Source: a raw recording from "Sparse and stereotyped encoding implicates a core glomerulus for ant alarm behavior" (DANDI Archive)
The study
The authors image odour-evoked calcium signals in the antennal lobe, the brain's first smell centre, of living clonal raider ants (Ooceraea biroi). They ask how alarm pheromones are represented across its glomeruli and how alike this is between individuals.

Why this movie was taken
It is one of many recordings made with alarm pheromones, general odorants or paraffin oil (negative control) in different ants; it was not chosen for what it shows. A worker, 92-99 days into adulthood, received the alarm pheromone 6-methyl-5-hepten-2-one (12%) from 2.3 to 7.3 s. Olfactory sensory neurons express GCaMP6s (ObirOrco-QF2, 15xQUAS-GCaMP6s), brighter when calcium rises; the line also carries ie1-DsRed. Right antennal lobe; up is lateral, right anterior, though the picture may be rotated or mirrored. Left: fluorescence, dim planes brightened. Right: largest rise over the first two volumes, black 0% or less to white +191%; falls are not shown. Two-photon, 40 volumes about 1.2 s apart, 0-47.18 s; 0.385 µm per pixel. Each frame projects 8 of 33 planes (35-140 µm deep, 15 µm apart), so depth is lost and structures between planes may be missed. Sideways shifts were corrected; depth drift and bleaching were not. Movement can cause speckle, patches or bright edges at right.

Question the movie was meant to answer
Does calcium in the antennal lobe change around this odour, and if so where, when and for how long?

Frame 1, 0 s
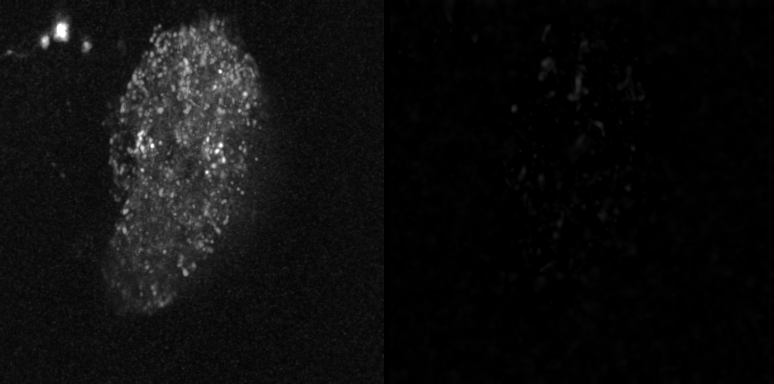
The antennal lobe is at rest, about two seconds before the alarm pheromone arrives. It is built of glomeruli, knots of neuropil where axons of olfactory sensory neurons from the antenna meet local interneurons and projection neurons. In insects generally, neurons sharing a receptor converge on the same glomerulus, so an odour's identity becomes a pattern of active glomeruli; ants have about 500. Odour opens receptor channels formed with Orco, the antennal neurons fire, and calcium enters their terminals. Because GCaMP6s is driven by Orco, it reports this sensory input, not the lobe's output neurons.

Resting GCaMP6s fluorescence fills an elongated lobe packed with fine grains, probably axon varicosities and small bundles, with brighter clusters midway along both flanks. Stacked planes blur individual glomeruli together. The few very bright bodies outside the lobe are of uncertain identity, possibly cells carrying DsRed. The change map holds only faint specks and short streaks, as expected for a volume that is itself half of the baseline; they probably reflect noise and slight movement more than firing.

The experiment asks whether 6-methyl-5-hepten-2-one, a ketone, recruits a few glomeruli or many, and how long their calcium stays raised.

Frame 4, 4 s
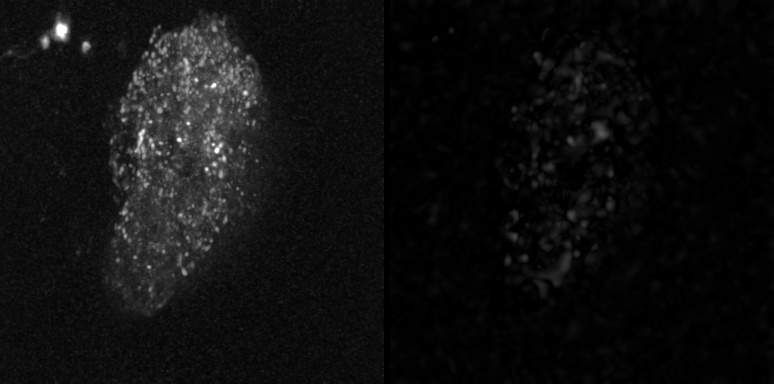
Sensory input to the antennal lobe has changed little just over a second into the alarm pheromone. Resting GCaMP6s fluorescence does not visibly climb across the lobe, and no large block of glomeruli lights up. The change map instead gains weak, scattered grains throughout the neuropil. These had already appeared around odour onset, too early to credit to the ketone, and the first two volumes look quiet partly because they are their own baseline. Single grains also brighten, dim or appear, including one between the two flank clusters, so slight movement in depth probably explains much of the speckle.

A small patch beside one flank cluster is the clearest spot so far, with a rise of about 40%. It was already up by about a quarter in the volume that began as the odour valve opened, together with the speckle, so drift of a bright cluster into the imaged planes is as likely as calcium. In a second trial of the same odour in this ant, the matching site stays near baseline throughout the pulse, which favours drift. On the opposite flank, toward the broad end, another spot is just beginning to show, at about 15%; it is still too faint to tell from the grains. A second, curved patch near the narrow end has also appeared only now.

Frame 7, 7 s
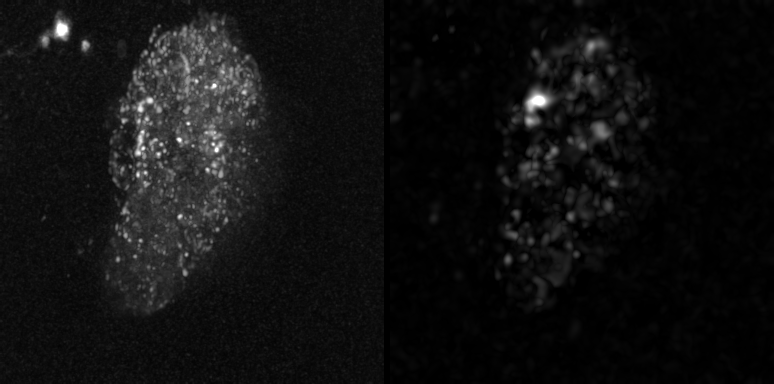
Sensory axon terminals in one spot are now taking in calcium strongly, very probably in response to the alarm pheromone. On the flank opposite the earlier candidate, toward the broad end, a compact patch jumps from about 15% to 90% above baseline some 2.5 s after odour onset, holds for a second volume, then reaches the top of the map's scale as the pulse nears its end. A smaller spot just beside it climbs in step, from about 5% to 35%, 45% and 100%. The first jump comes while the grains of the rest of the lobe barely move, so a depth shift does not easily explain it. The same site lights up by 5 s in a second trial of this odour in the same ant, as expected if one glomerulus, perhaps with a neighbour, receives axons tuned to this ketone. The lag probably combines odour travel, slow GCaMP6s kinetics and volume-by-volume sampling.

In the latest volume, grains along that flank also brighten, weaker patches spread through the neuropil, and a curved strand near the broad end stands out. The grains shift more at this step, so movement probably adds the spread and some of the final jump. The earlier candidate brightens only then, with the speckle, which again suits depth better than odour input.

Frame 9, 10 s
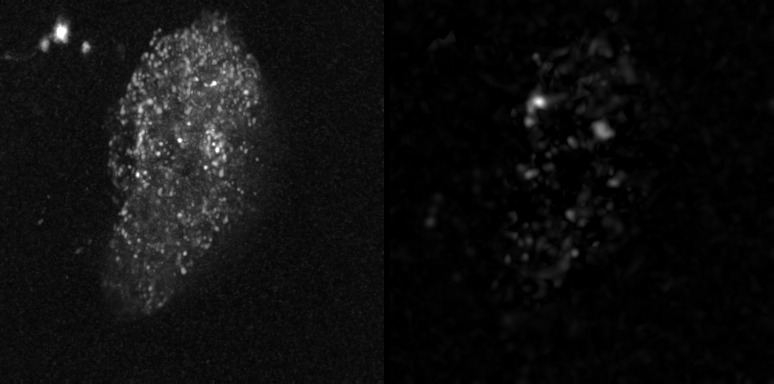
Calcium in the most strongly driven sensory terminals is probably starting to fall now that the alarm pheromone has ended. The flank patch near the broad end stays near the top of the scale about a second after offset, then becomes dimmer and smaller, though clearly raised, with its weaker neighbour falling beside it from about 90% to 65%. Slow clearance of calcium and slow GCaMP6s decay would both make the signal outlast the odour.

Much of the wider speckle fades in the latest volume, as the curved strand and the bright grains along that flank also become fainter in the raw fluorescence. Such coordinated loss suggests that a depth shift caused much of the apparent spread, and it could exaggerate both the rise and the fall of the main patch.

The patch beside the opposite flank cluster does not fade with them and stands out slightly more clearly. Its separate course does not make it a second responding glomerulus: it has crept up since odour onset without a clear step, as a cluster drifting slowly into an imaged plane would, and the matching site stays near baseline at this time in the second trial.

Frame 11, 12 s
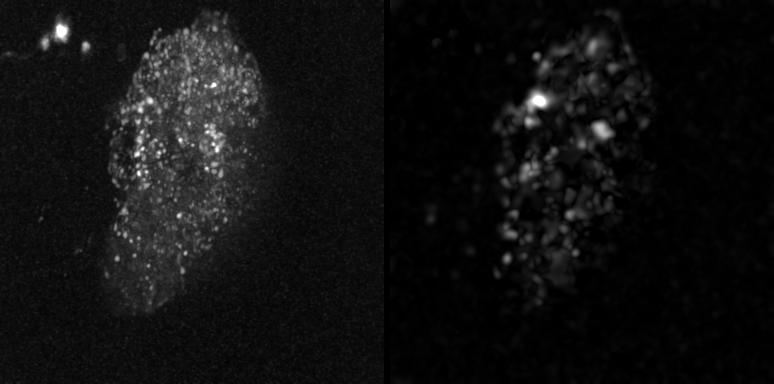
Sensory terminals in the flank patch near the broad end probably still hold raised calcium about five seconds after the alarm pheromone ended, but the brain is now moving enough to hide and reveal them. At 11 s the patch falls to a rise of about 50%, then returns to the top of the scale a volume later, as grains brighten across the lobe and are rearranged in the raw fluorescence. A second burst of firing is possible, but movement carrying the patch out of an imaged plane and back is simpler. At 11 s the lobe's grains look much as they did near 4 s, before the patch had risen, yet the patch is about three times as bright on the map as it was then and its neighbour four times. Some calcium elevation therefore survives the change in depth.

The patch beside the opposite flank cluster grows from about 70% to 110% over the same volumes, with most of the gain at the step when the grains rearrange. Growth so long after the odour, tied to movement, fits a bright cluster drifting into the imaged planes better than a responding glomerulus.

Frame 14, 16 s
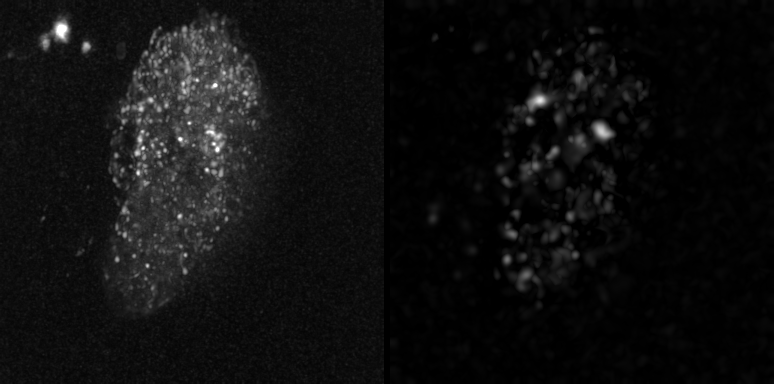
Sensory terminals in the flank patch near the broad end are still raised almost nine seconds after the alarm pheromone ended, while brain movement makes their signal swing. The patch dips, returns to the top of the scale and dips again, in step with strands at that end, so the swings suggest movement, perhaps pulsation, rather than bursts of firing. Beneath them the smaller neighbour is slowly losing signal, from about 105% at 12 s to 55% now. Because that spot is not clipped by the display, it is the better sign that calcium in these terminals is declining.

The patch beside the opposite flank cluster does not hold steady: it dips, brightens and dips in the same volumes. Swinging with the movement while creeping upward on average, it behaves like a bright cluster near the edge of an imaged plane and is a poor candidate for an odour response.

A curved strand near the narrow end also brightens quickly, from about 10% at 13 s to 50% at 16 s. It may be a bundle of axons firing late or spontaneously, or a fibre drifting into view.

A faint, smooth, angular area between the flank clusters becomes easier to see. It may be a glomerulus with weakly raised calcium, but its rise is small and late.

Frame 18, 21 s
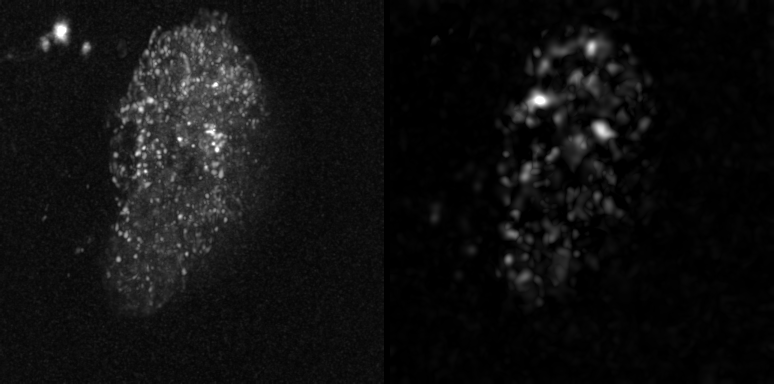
Thirteen seconds after the alarm pheromone ended, calcium in the responding terminals is probably still coming down slowly. The flank patch near the broad end strengthens, dims at 19 s and then returns to the top of the scale, but even at that bright moment its smaller neighbour reaches only about 60%, against 105% at 12 s. The curved strand at the broad end and a spot beside it follow the same dips and returns, so movement in depth rather than renewed odour input probably sets this rhythm.

The patch beside the opposite flank cluster peaks at about 18 s and slips back near its earlier level, keeping its position and outline. It has risen slowly since before the odour could have acted, and gradual drift in depth explains that better than continued firing.

Near the narrow end, the curved strand that brightened late is strongest at 17 s, about 65% above baseline, and then fades smoothly, barely affected by the swings elsewhere. So smooth a course could be a delayed or spontaneous calcium event in a few axons, although nothing like it appears there in the second trial, and a fibre moving through the plane is not excluded.

The angular area between the flank clusters nearly disappears at 18 s and returns a volume later. Calcium falling and rising that quickly is less likely than a depth shift, so my suggestion that it is a weakly responding glomerulus now looks weaker.

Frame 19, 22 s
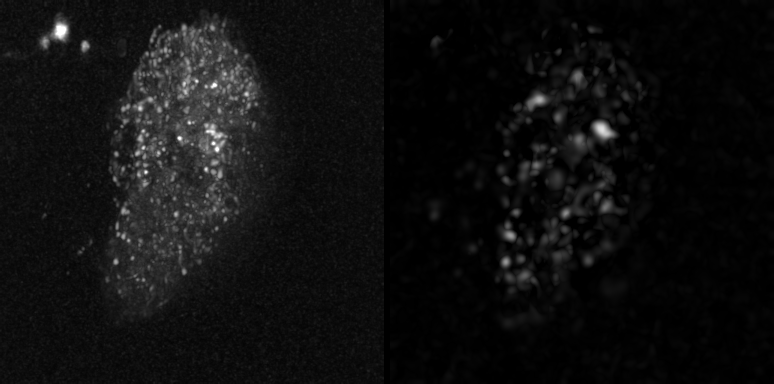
Brain movement dominates this volume, about 15 s after the alarm pheromone ended, and there is no sign of new sensory firing. The flank patch near the broad end drops from the top of the scale to a moderate level within one volume, its neighbour falls with it, and the curved strand and the spot beside it almost disappear. Their loss together, alongside rearranged grains in the raw fluorescence, fits structures leaving the imaged planes better than several inputs falling silent at once. A drop this abrupt says little about how fast calcium itself is recovering.

The patch beside the opposite flank cluster keeps its brightness and outline. Surviving one quick shift does not make it a calcium plateau, because a cluster tall enough in depth would survive too, and the matching site gives no rise during the odour in a second trial of this ant. Slow drift since baseline remains the simpler cause.

The angular area between the flank clusters persists faintly this time. A dim, rounded area appears nearer the narrow end; its smooth outline could suit a glomerulus, but its late onset during this shift makes an odour response doubtful.

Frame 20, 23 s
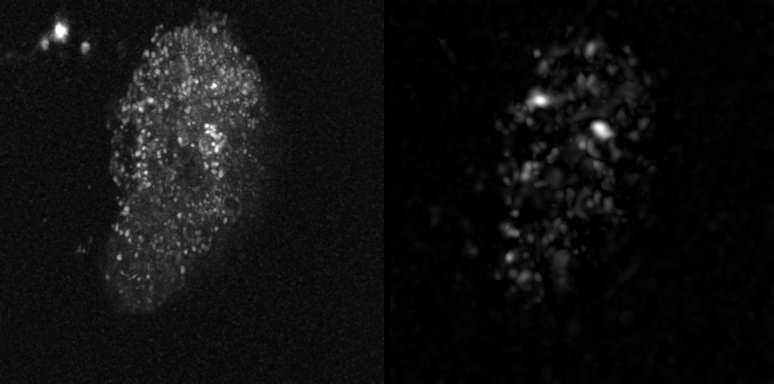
The flank patch near the broad end returns to the top of the scale in a single volume, which shows how strongly depth controls what is seen of the responding terminals. Grains are rearranged in the raw fluorescence, the narrow end's outline changes, and a spot reappears weakly at the broad end, so brain movement fits better than a fresh burst of firing. The smaller neighbour returns only to about 45%, less than the 60% it reached at 21 s, so calcium in these terminals is probably still falling beneath the swings.

The patch beside the opposite flank cluster is slightly brighter and more compact about 16 s after the odour ended. A gain this late, with no new odour and during a shift of the whole lobe, is what a depth change would produce and not what a fading odour response should do.

The angular area between the flank clusters and the rounded area nearer the narrow end both fade, which weakens the case that either is a responding glomerulus.

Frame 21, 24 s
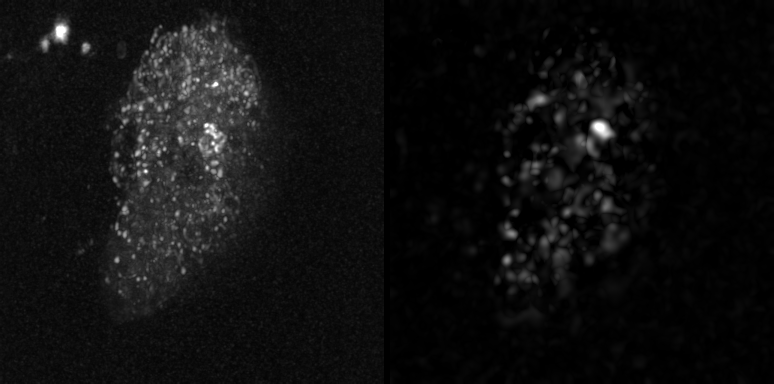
Brain movement probably dominates again: the lobe seems to alternate between two depths, with no sign of new sensory firing. The flank patch near the broad end drops from the top of the scale to a moderate level, and spots at that end fade. Meanwhile the angular area between the flank clusters and the rounded area nearer the narrow end return, as they did at 22 s. This repeated opposition fits different structures taking turns in the imaged planes. It doesn't rule out raised calcium in the smooth areas, because a glomerulus could be visible at only one depth; volumes from the same phase need comparing.

Sensory terminals beside the opposite flank cluster remain raised about 17 s after the odour ended, and their patch grows larger and brighter. A crescent beside it also strengthens, outlining a dark centre. This could be part of a glomerulus's rim, but a slightly displaced bright cluster would leave the same edge, so the late gain is weak evidence for calcium.

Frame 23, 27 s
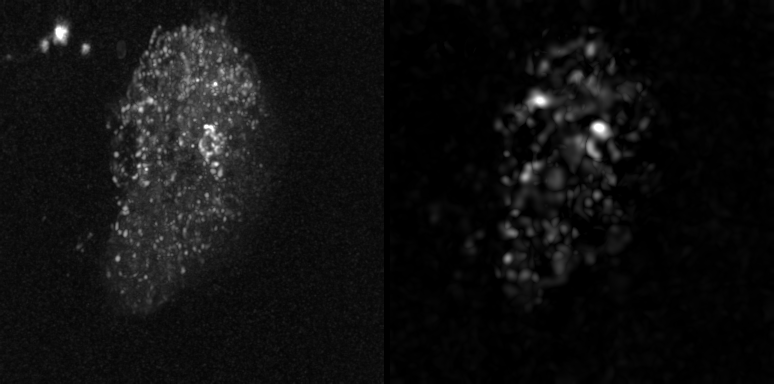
Brain movement probably pauses for one volume and then resumes, with no clear sign of renewed sensory firing. The lobe's grains stay nearly in place from 24 to 25 s, then rearrange by 27 s as the flank patch near the broad end returns close to the top of the scale and new spots appear at that end.

This time the rounded area nearer the narrow end stays visible, and the angular area between the flank clusters persists more faintly. My picture of a lobe alternating between two depths was therefore too simple: these smooth areas do not always oppose the broad-end patch. Weakly raised calcium in either remains possible, but their late onset still argues against a direct odour response.

Sensory terminals beside the opposite flank cluster remain raised about 19 s after the odour ended. Their patch holds at 25 s and then shrinks slightly, while the crescent stands apart along a ring of bright grains in the raw fluorescence. That ring may outline a glomerulus, but its clearer appearance after the shift suggests a depth change more than calcium recovery.

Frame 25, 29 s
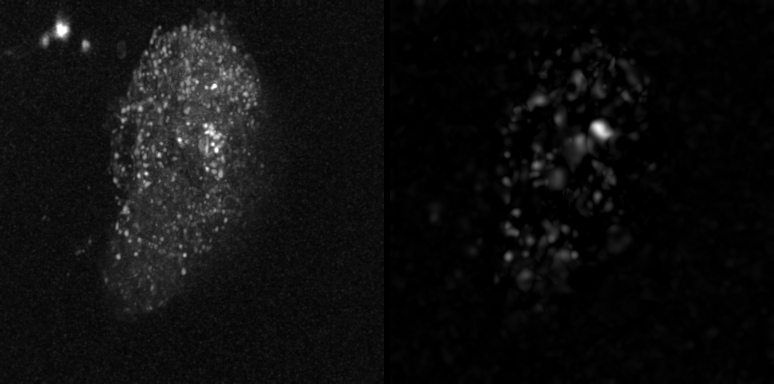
Calcium in the terminals that answered the alarm pheromone has probably fallen well back by about 22 s after it ended. The flank patch near the broad end drops to a modest level by 28 s and to about 55% at 29 s, and its smaller neighbour is almost back to baseline. Movement contributes to such drops, but at 29 s the grains in the rest of the lobe lie much as they did at 7 s, when the patch was at the top of the scale and the neighbour near 100%. At a similar depth, then, both are far dimmer, which is the best evidence so far of recovery.

The patch beside the opposite flank cluster is strongest at 28 s, then dims slightly while staying in place. The neighbouring crescent disappears in the same volume and the raw ring of grains breaks into separate bright spots, so this dip belongs to the depth shift and is no sign of calcium recovering there.

The angular area between the flank clusters and the rounded area nearer the narrow end persist through this rearrangement, the former becoming slightly clearer. Movement between nearby depths explains them less easily now; late, weak calcium elevation or slow depth drift both remain possible.

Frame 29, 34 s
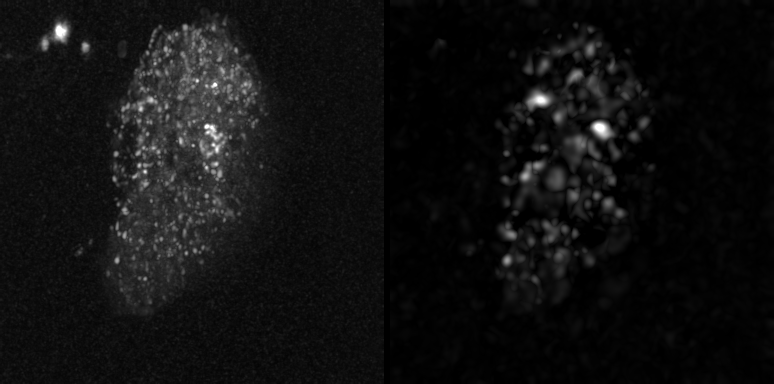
Sensory terminals beside the opposite flank cluster still show raised signal about 26 s after the alarm pheromone ended. Their patch even brightens slightly from 31 s, at the broad-end edge of a ring of bright grains that re-forms in the raw fluorescence as the neighbouring crescent returns. Calcium simply clearing slowly should not produce a renewed gain, so a lasting depth change that favours these bright varicosities now seems more likely, although continued firing is not excluded.

Brain movement probably drives the faster changes. The flank patch near the broad end strengthens by 30 s, collapses at 33 s and returns to the top of the scale at 34 s, when grains brighten across the lobe and are rearranged in the raw fluorescence.

The rounded area nearer the narrow end almost vanishes at 30 s, returns, fades and is clearest at 34 s, so I was too quick to say movement explained it poorly. The angular area flickers less and remains the better, though weak, candidate for late calcium elevation.

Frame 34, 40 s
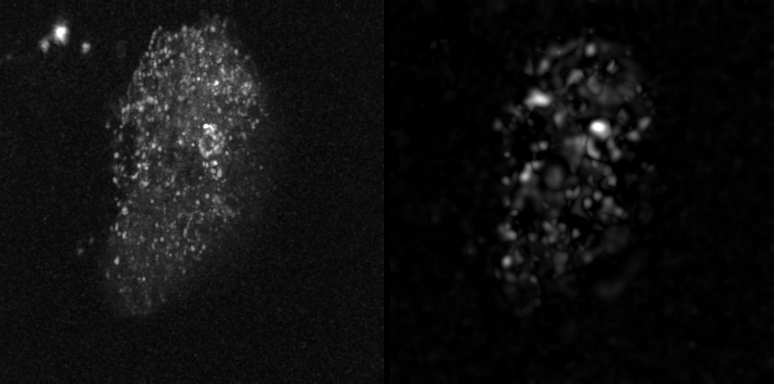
Sensory terminals beside the opposite flank cluster still show raised signal about 33 s after the alarm pheromone ended. Their patch stays near the top of the scale in every volume, with no sign of recovery. The crescent strengthens at 36 s and persists, as the raw ring of bright grains opens around a darker centre. In honeybees, sensory axons end mainly in a glomerulus's outer rind, so this ring is probably one glomerulus cut across. Its rim becoming clearer this late fits a new, steadier imaging depth better than fresh firing, and weakens the plateau as evidence of a lasting odour response.

Brain movement is probably smaller after 36 s. The flank patch near the broad end drops sharply then, together with an arc at that tip, and recovers only partly and gradually.

The rounded area nearer the narrow end persists throughout, dimming at 40 s, so the angular area is no longer clearly the steadier of the two. Slow depth drift could explain both.

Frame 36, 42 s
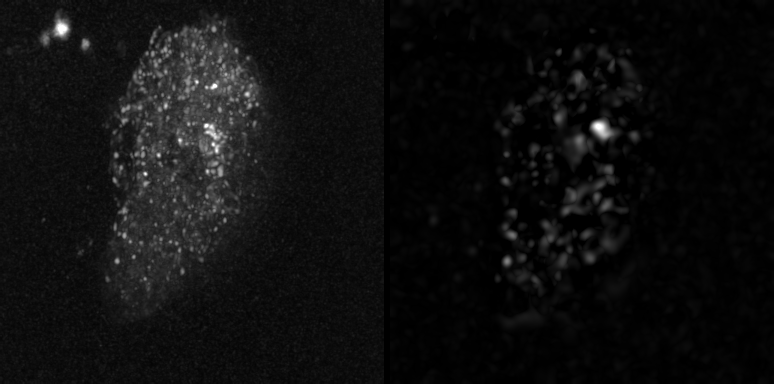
Brain movement probably returns in one abrupt step, the largest of the recording so far, with no sign of new sensory firing. At 41 s the flank patch near the broad end and the arc at that tip strengthen; by 42 s both are nearly gone, along with the crescent and the rounded area. The ring of bright grains breaks into separate spots, a branching streak appears on its narrow-end side, and a faint band marks the narrow tip, where the lobe's edge has moved. Terminals in so many places are unlikely to lose calcium together within a volume, so the steadier depth I inferred after 36 s was only temporary. The broad-end patch's disappearance here is therefore not a measure of its recovery.

The patch beside the opposite flank cluster remains raised about 35 s after the odour ended, slightly broadened. Surviving the jump shows only that it does not depend on one exact depth, as a tall bright cluster would not; with its slow growth and its absence during the odour in a second trial, this adds nothing for lasting calcium elevation. The angular area also persists while the rounded one vanishes, making it again the steadier of the two.

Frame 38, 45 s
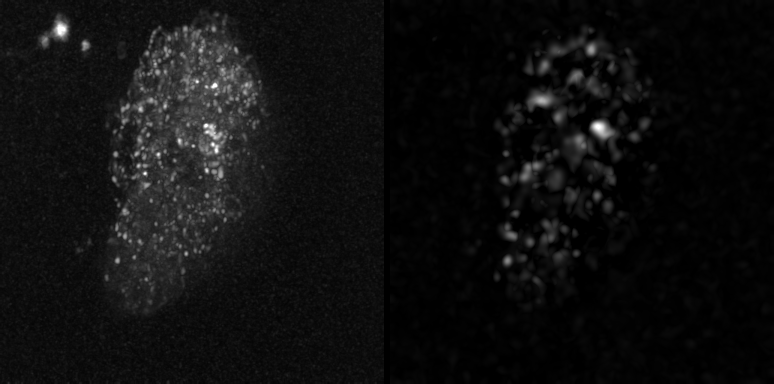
The lobe is probably settling back toward its earlier imaging depth, with no sign of new sensory firing. The flank patch near the broad end, almost absent at 42 s, reappears weakly at 44 s and strengthens by 45 s without reaching the top of the scale. The smaller spot beside it barely returns, to about 10%, against 105% at 12 s; lasting recovery of the responding terminals would look like this, though the depth is not quite the same. The arc at that tip and the rounded area nearer the narrow end return too, while the branching streak breaks up and the narrow tip's outline becomes rounder in the raw fluorescence. Structures so far apart are more likely to return together through movement than through fresh odour input, especially as the same group vanished together.

The patch beside the opposite flank cluster dips slightly at 44 s and recovers, still raised about 38 s after the odour ended. The angular area persists throughout. Neither shows the decline expected as an odour response ends, so slow drift since baseline is the likelier cause of both.

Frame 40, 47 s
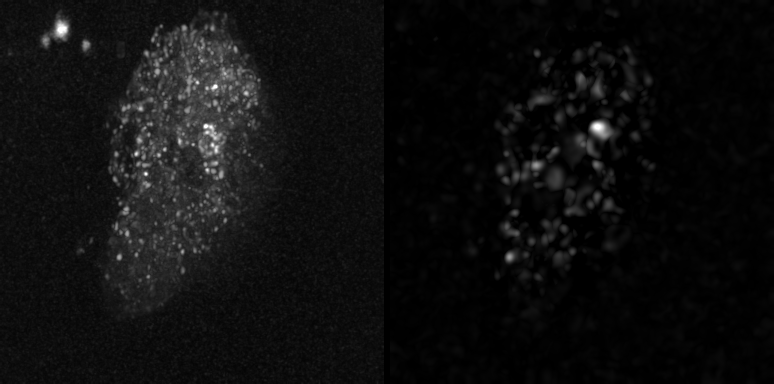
Brain movement probably shifts the lobe's depth once more as the recording ends, with no sign of new sensory firing. The flank patch near the broad end dims in two steps to about 45%, the arc at that tip breaks up, and the crescent returns at 47 s as the raw ring of grains reopens around a dark centre. The angular area fades while the rounded area becomes clearer, so the angular one is not insensitive to movement.

The broad-end patch remains the best candidate for an odour response: it rose about 2.5 s into the alarm pheromone, outlasted it, and its smaller neighbour has now fallen from about 100% to baseline. Its rise at the same site in a second trial of this odour in the same ant supports this, although movement prevents an exact duration.

The patch beside the opposite flank cluster still shows raised signal about 40 s after the odour ended, bright and slightly more compact. Across the recording it has followed the lobe's slow drift, and it does not respond to the odour in the second trial, so it is probably a bright cluster carried into the imaged planes. The lobe shows no broad recruitment of glomeruli; paraffin oil controls in this ant would still be needed to exclude a response to the change in air flow.

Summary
In the ant's antennal lobe, axons of olfactory sensory neurons end in glomeruli, and GCaMP6s reports calcium in these inputs. At 0 s the lobe was at rest, with many bright grains, probably axon varicosities. The alarm pheromone arrived from 2.3 to 7.3 s without visibly recruiting the whole lobe. About 2.5 s after onset, a compact patch on one flank, toward the broad end, rose to about 90% above baseline while the grains around it barely moved, and reached the top of the scale by 7 s. A smaller spot beside it rose with it to about 100%.

Brain movement in depth then made the patch dip and return, strong at 12, 21 and 34 s and nearly gone at 42 s. Beneath these swings the signal declined: the smaller spot peaked near 105% at 12 s and near 60% at 21 s, and ended near baseline. A patch beside the opposite flank cluster brightened slowly from odour onset to about 27 s and stayed raised to 47 s, following the lobe's drift. Smooth areas between the flank clusters and nearer the narrow end did much the same.

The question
Yes, probably: calcium rose in one small site, the flank patch near the broad end with its close neighbour, perhaps one or two glomeruli. It began between 3.6 and 4.8 s, was strongest from about 7 to 15 s and outlasted the odour. Volumes at similar depth show it well down by 29 s, from the top of the scale to about 55%, with the neighbour almost at baseline. Movement and clipping of the display prevent a closer duration. A second trial of this odour in the same ant gives the same site and onset and a fall over a similar period, and 4-methyl-3-hexanol activates a spot near there too, with others. The patch beside the opposite flank cluster stays near baseline at the matching site during the odour in the second trial, so it is better explained by drift. Sparse recruitment agrees with other work in this species, where few of about 500 glomeruli respond to alarm pheromones (PMC11265976). No paraffin oil trial was compared, and a brief or weak response could be hidden by movement or lie between the projected planes.

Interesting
First, the responding terminals stay raised for roughly 15 to 20 s after the odour. They could be firing on, clearing calcium slowly or sensing lingering odour. In flies, some sensory axons also show calcium responses that outlast the odour (PMC5960692). I am moderately confident of the slow decline. Varying pulse length, with a calcium-insensitive reference in the same axons, would separate these causes from movement.

Second, bright grains form a ring around a dark centre beside the opposite flank cluster, clearest at 28 and 39 s. Sensory terminals may occupy a glomerulus's rim, leaving its core to other neurites; in this ant's 4-methyl-3-hexanol trial, one responding patch also has a dark centre. I am moderately confident that the ring exists, less that it is one glomerulus. A finely spaced stack with synaptic and projection-neuron labelling would test this.

Third, a curved strand near the narrow end brightens between 13 and 17 s and then fades smoothly, although the odour ended at 7.3 s and the second trial shows nothing there. It could be delayed or spontaneous firing in a few axons, or a fibre moving through the plane. My confidence is low. Recording without odour, at finer depth steps, would show whether such events occur alone.

